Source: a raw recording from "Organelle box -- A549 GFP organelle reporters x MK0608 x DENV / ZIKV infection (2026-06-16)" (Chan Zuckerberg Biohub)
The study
Live human A549 lung adenocarcinoma cells, each well with one GFP organelle marker and one mCherry virus reporter, are filmed in 3D on a spinning-disk confocal, with or without dengue or Zika virus, in the antiviral MK-0608 (blocks viral genome replication) or its solvent DMSO.

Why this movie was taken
It is one of 9 fields of well A2, uninfected with DMSO: the control for the drug-treated and dengue-infected wells with this marker. Fields may overlap and are not independent replicates. Top left: GFP-TOMM20 (mitochondrial outer membrane), a maximum projection that may not span the cells' whole depth. Top right: label-free phase, one plane. Bottom left: mCherry pAL40, a dengue infection sensor; from general knowledge, such sensors sit in the endoplasmic reticulum and enter the nucleus when cut by viral protease. Bottom right: merge, GFP green, mCherry magenta. Four frames, 0, 6, 12 and 18 h after the first; 0.353 µm per pixel. Fluorescence is reduced in size, gamma 0.7, and can saturate; bleaching, drift and focus are uncorrected. Cells may move, divide or detach unseen between frames.

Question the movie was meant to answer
Without virus or drug, how do the mitochondria, the sensor's distribution and the cells look over 18 h, and does anything change?

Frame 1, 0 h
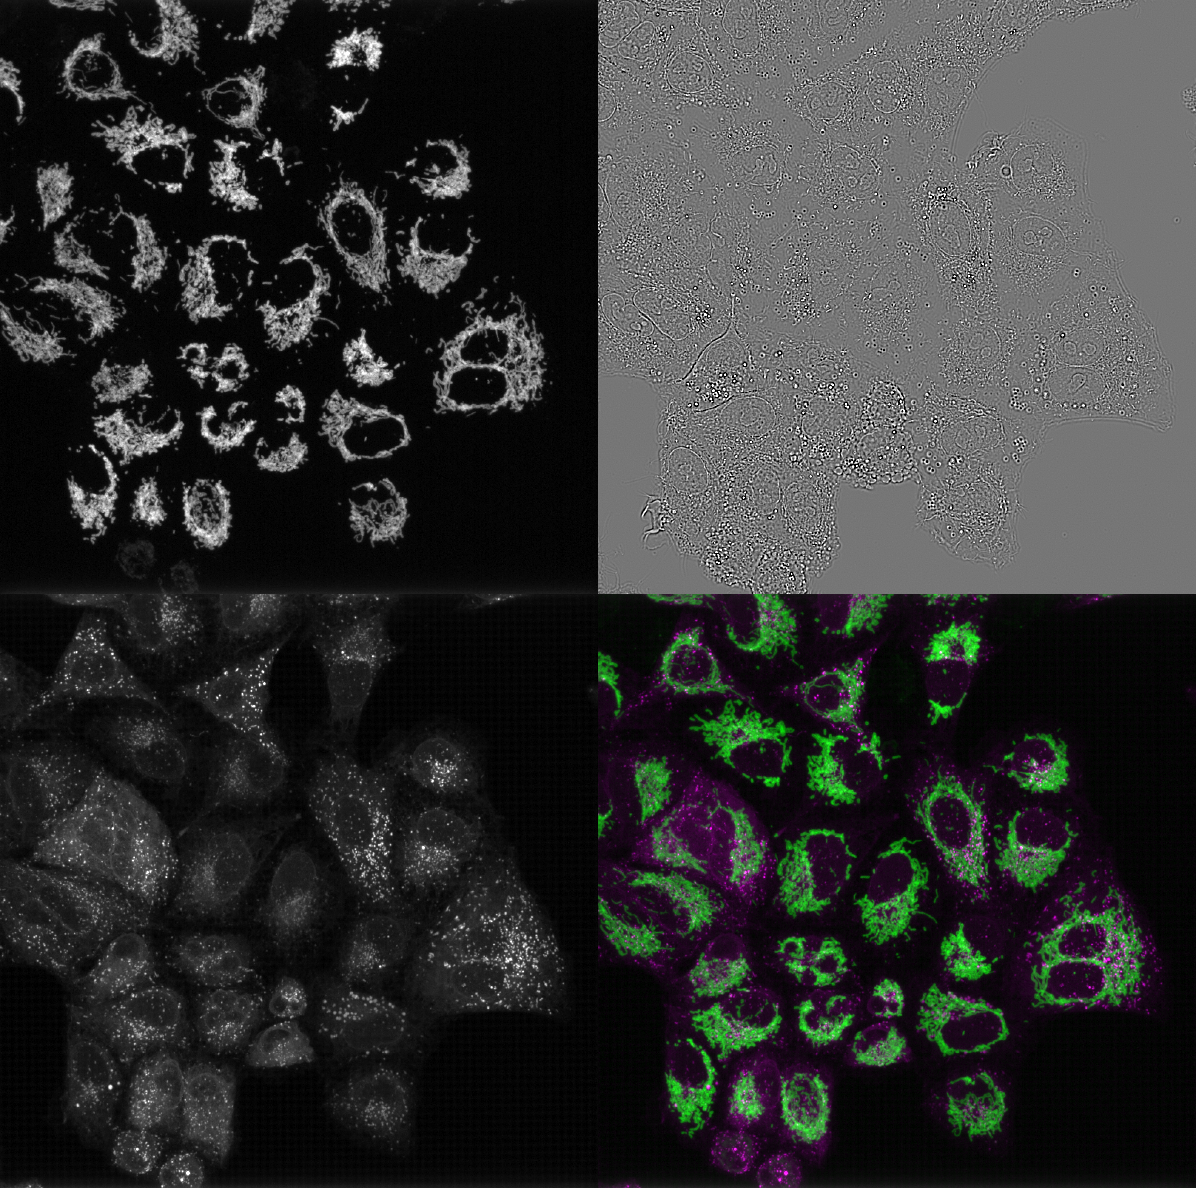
These A549 cells are growing as an epithelial patch of mostly intact, well-spread cells, with about a quarter of the field still bare, and nothing yet suggests infection or widespread stress. TOMM20 sits in the mitochondrial outer membrane as part of the protein-import machinery, so it outlines an organelle that continually fuses, divides and travels along microtubules. Here the mitochondria are mostly short-to-long tubules, packed into crescents or rings around unlabelled nuclei, with single tubules reaching toward the periphery. One large cell at the free edge appears binucleate, its mitochondria encircling both nuclei; failed cytokinesis or fusion could explain that.

Uncut, such sensors are held on the endoplasmic reticulum (in a similar reporter, PMC9640912). Here the sensor fits that: it forms a cytoplasmic haze and fine rims that trace the nuclear envelope, plus bright puncta. Nuclei carry a faint haze, brighter than thin cytoplasm beside them but mostly dimmer than the mitochondria-rich cytoplasm. The puncta are possibly lysosomes, where mCherry fluorescence can persist (PMC3931630), or aggregates. Their number varies greatly between cells, so puncta alone cannot indicate infection.

Phase shows thin lamellae at the open border and many granules or droplets. Two neighbouring cells by a notch in the lower border are compact, granular and blebbed; the smaller has several dark nuclear lobes, so they could be recent daughters or stressed cells. Two small, round cells at the lower edge carry sensor but little TOMM20 signal; they could be mitotic, poorly attached, dying or low expressers.

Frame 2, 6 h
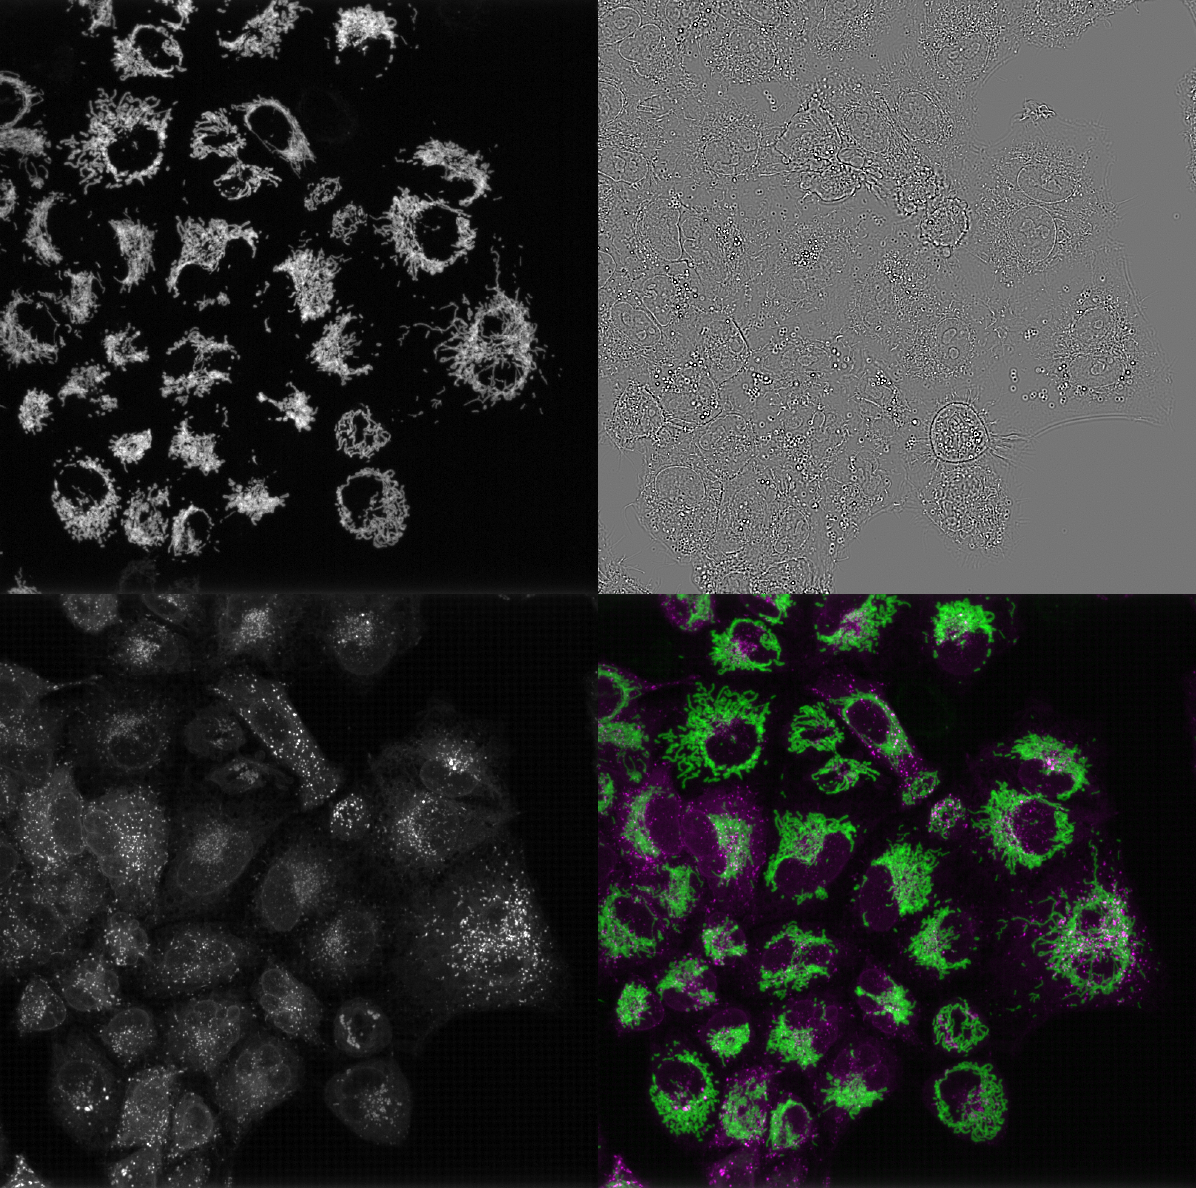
Uninfected cells in this patch are dividing and moving. Beside the lower free edge, one cell has rounded up but stays anchored by retraction fibres, which fits mitosis better than death. Its TOMM20 network is a loose shell around an empty centre, probably where the spindle and chromosomes lie, and its sensor puncta line the same space; no DNA label confirms this. Mitochondria often fragment in mitosis (PMC8595210), yet here they stay distinctly tubular. Two close pairs of smaller cells higher in the patch, with compact mitochondria and irregular, refractile borders, are probably recent daughters. One pair is puncta-rich and lies where a single puncta-rich cell sat before, which supports a division between frames.

The two blebbed cells by the lower notch have probably recovered: spread cells now occupy their place, and their nuclei are clusters of lobes outlined by sensor. Several neighbours have lobed nuclei too, perhaps from imperfect chromosome segregation or from nuclei re-forming after mitosis. The two round, TOMM20-dim cells have probably flattened: similarly dim, spread cells now lie there, favouring low expressers over dying cells.

The large edge cell keeps two mitochondrial rings and now extends longer tubules outward, while its sensor puncta gather nearer the nuclei. Elsewhere mitochondria remain tubular, without widespread fragmentation. No nucleus strongly accumulates sensor, so even rounding and division give no obvious false infection signal here.

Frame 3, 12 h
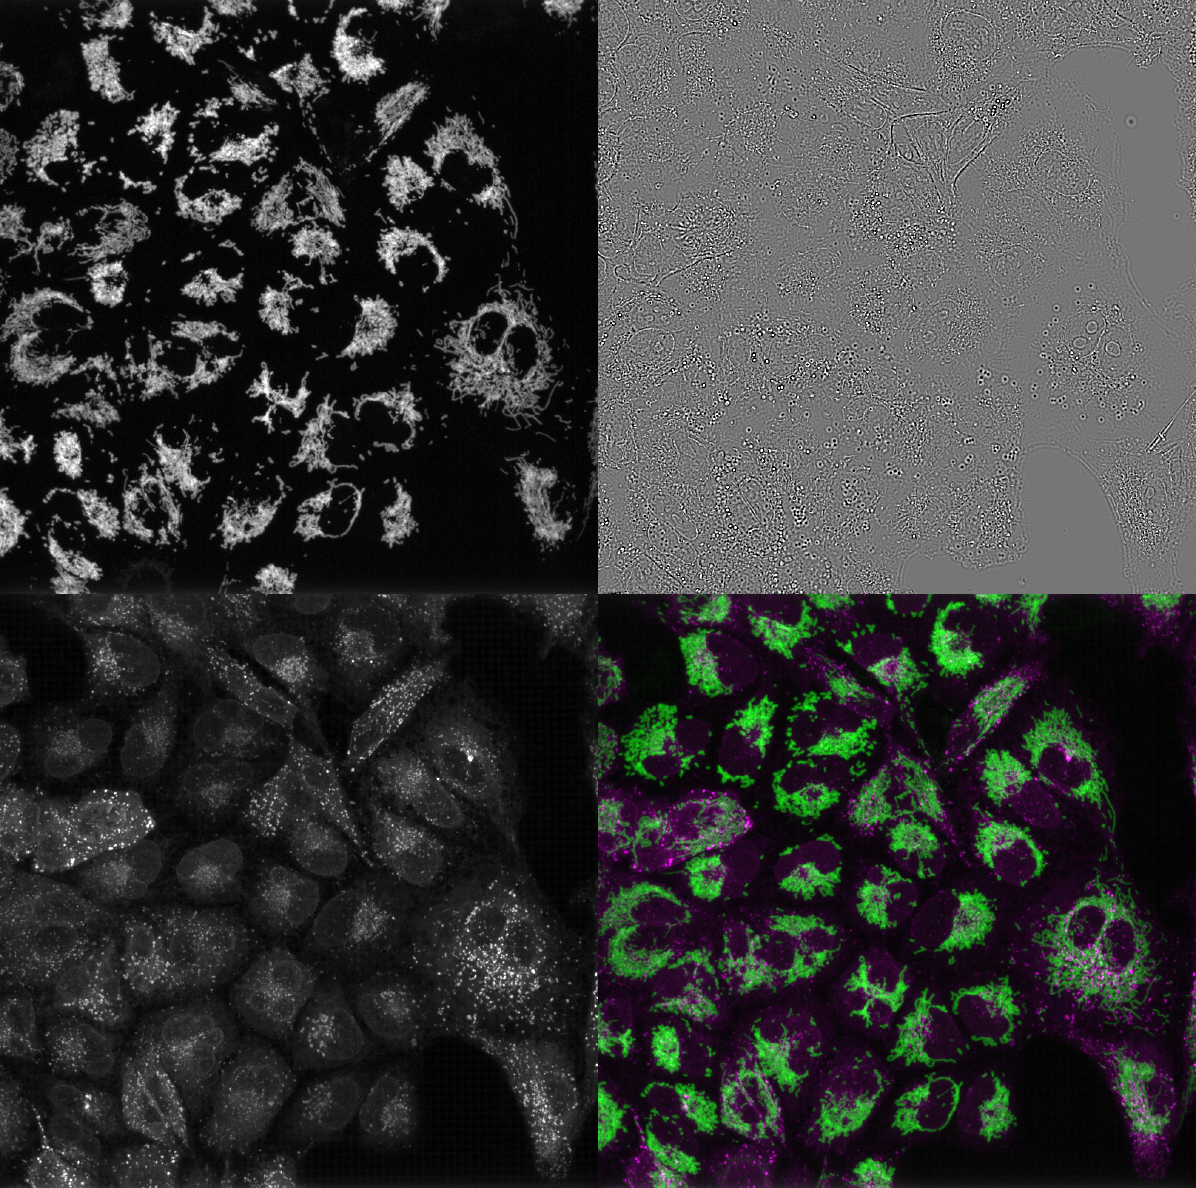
The uninfected patch has grown denser, with more mitochondria-bearing cells in view and bare area falling from roughly 22% to 10% of the field. Division and migration probably both contribute; the spindle-shaped cell now bridging the gap beside the large edge cell seems to have migrated in. The rounded cell has gone and spread cells occupy its area, consistent with finished mitosis, though its daughters cannot be identified.

Mitochondrial layout follows cell shape. Crowded cells hold compact, juxtanuclear masses of mostly short tubules with scattered fragments, elongated cells align tubules along their long axis, and the spread edge cell keeps a long network. Microtubule arrangement probably drives this, and there is no patch-wide collapse. The edge cell's two nuclei now lie side by side, strengthening the binucleate reading. A puncta-rich cell near the lower edge now shows two flattened nuclei pressed along a straight seam inside one mitochondrial ring, so it is probably binucleate too. Lobed nuclei persist; one such cell sits almost where it was 6 h ago, so its lobes are probably not just a brief stage after mitosis.

Sensor puncta still vary widely, and often cluster with the mitochondria at an indented side of the nucleus, perhaps around the centrosome. Nuclear haze is about twice that of thin cytoplasm but only about two-thirds of that in the mitochondria-rich cytoplasm, much as at 0 h. It could be leaked or out-of-focus reporter, or simply reflect nuclear thickness, so this baseline must be exceeded before infection is inferred.

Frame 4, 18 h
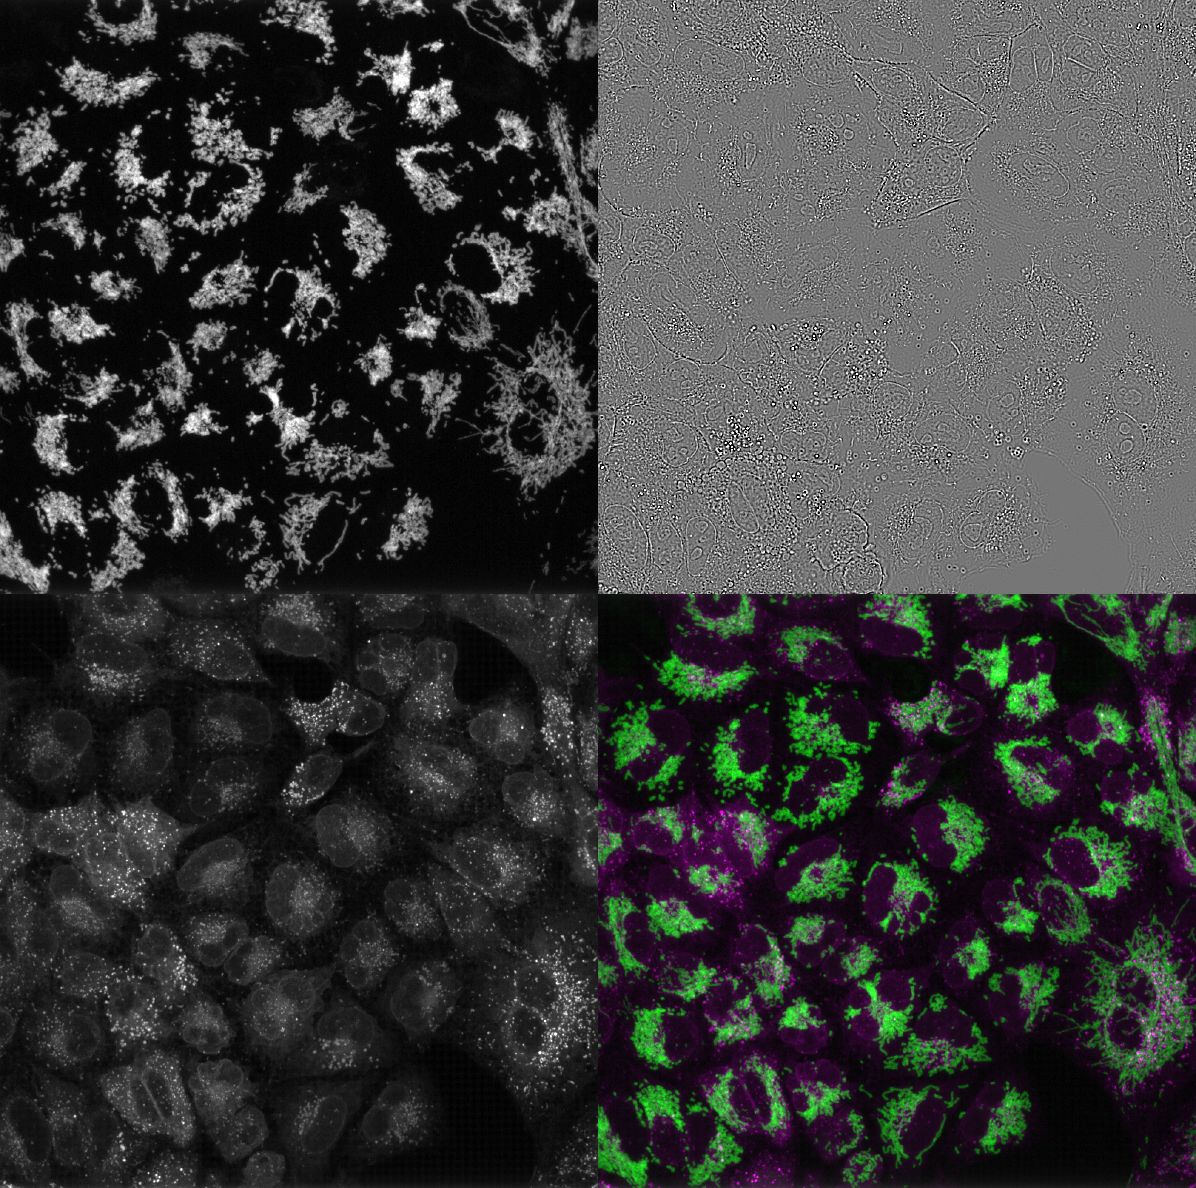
The uninfected patch is now nearly confluent, with only a few per cent of the field bare. Its interior holds more, smaller cells, several in close pairs with compact mitochondria, probably recent daughters whose divisions fell between frames. The upper free edge has filled with cells, including elongated ones carrying long, aligned tubules, probably migrants. The dark patches that the sensor leaves beside puncta-rich, taut-edged cells are not gaps: phase shows cells there, with nuclei and very dim TOMM20, so they are low-reporter cells. The reporters therefore miss part of the population.

The binucleate edge cell has shifted outward and its two nuclei have turned end to end, yet its long network persists. The smaller binucleate cell and several cells with lobed nuclei also remain, so abnormal nuclei are part of this uninfected baseline. Many crowded cells now show rounder, looped or separate mitochondria. Detached pieces are not clearly shorter (median about 2.3 µm, against 2.2 µm at 0 h), but clearly elongated ones have fallen from about 20% to 10%. Crowding or recent division might favour fission, and mild stress might round or swell mitochondria, but changed cell thickness or focus could contribute, and there is no uniform fragmentation.

Sensor puncta remain uneven, and nuclear haze still mostly stays below that of the mitochondria-rich cytoplasm. Two small, refractile cells at the lower edge could be daughters or stressed cells. Overall, this control changes through growth and movement, without widespread death or an infection-like sensor shift.

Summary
Uninfected A549 cells grow as a motile epithelial patch, and their mitochondria, marked by TOMM20, reorganise as cell shape changes. At 0 h, spread cells hold mostly tubular mitochondria in rings or crescents around the nucleus. At 6 h, a cell rounds up on retraction fibres, probably in mitosis, with its mitochondria shelled around an empty centre; two cells that were compact and blebbed at 0 h have probably spread again, with lobed nuclei. By 12 h, the rounded cell is gone, spread cells occupy its place, and a spindle-shaped cell has entered the free space. By 18 h, the patch is nearly confluent: bare area has fallen from about 25% to 3%. Division and migration probably both contribute, although cells cross the field borders and no division is followed through. Crowded cells keep compact mitochondria beside the nucleus, whereas the large binucleate edge cell keeps long, radiating tubules, probably along microtubules. The dengue sensor stays as cytoplasmic haze, nuclear-envelope rims, puncta and only a faint nuclear haze, as expected without viral protease.

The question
Partly answered. Mitochondria stay distinct and perinuclear in all four frames. By 18 h many crowded cells show rounder, looped or separate profiles; clearly elongated detached pieces fall from about 20% to 10%, but their median length does not clearly fall. Three other fields of this well show the same loss of elongated pieces more weakly. Sensor puncta vary between cells at every time. Nuclear haze is about twice that of thin peripheral cytoplasm but mostly below the mitochondria-rich cytoplasm (median ratio 0.6–0.7 at 0, 12 and 18 h), with no clear trend. In a dengue-infected field at 18 h, sampled sensor-positive nuclei exceed their cytoplasm 9- to 32-fold, so this baseline is easily told from strong infection. Cells spread, move and become denser without widespread death. So the control does change, mainly through growth and rearrangement. Six-hour gaps hide divisions and losses, projection and focus limit mitochondrial length, low-reporter cells escape both markers, and effects of imaging or DMSO cannot be excluded.

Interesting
1. Abnormal nuclei are common without virus or drug. The large edge cell keeps two nuclei from 0 to 18 h, a smaller cell appears binucleate at 12 and 18 h, and several cells have lobed nuclei, one apparently from 6 to 18 h. Chromosome missegregation, failed cytokinesis or fusion could explain them; their origin is unknown. Another field of this well and a drug-treated uninfected field also contain lobed nuclei. A DNA and membrane label with frequent imaging would test this.

2. Mitochondria look rounder or looped in crowded cells by 18 h, while the spread edge cell keeps long tubules. Density might favour fission, or light exposure, nutrient depletion or cell thickness could explain it. Confidence is low to moderate. Full-depth 3D measurements across seeding densities, with an unilluminated endpoint and DRP1 inhibition, would separate these.

3. Puncta-rich cells are often elongated or taut-edged (clearest at 6, 12 and 18 h). The dark areas beside some of them at 18 h are cells with little reporter, not gaps, so lost adhesion is not shown. High sensor load, lysosomal build-up or stress might alter cell shape, or thin cells may simply reveal puncta better. Confidence is low. LAMP1 staining, stress markers and sensor-free cells would test this.

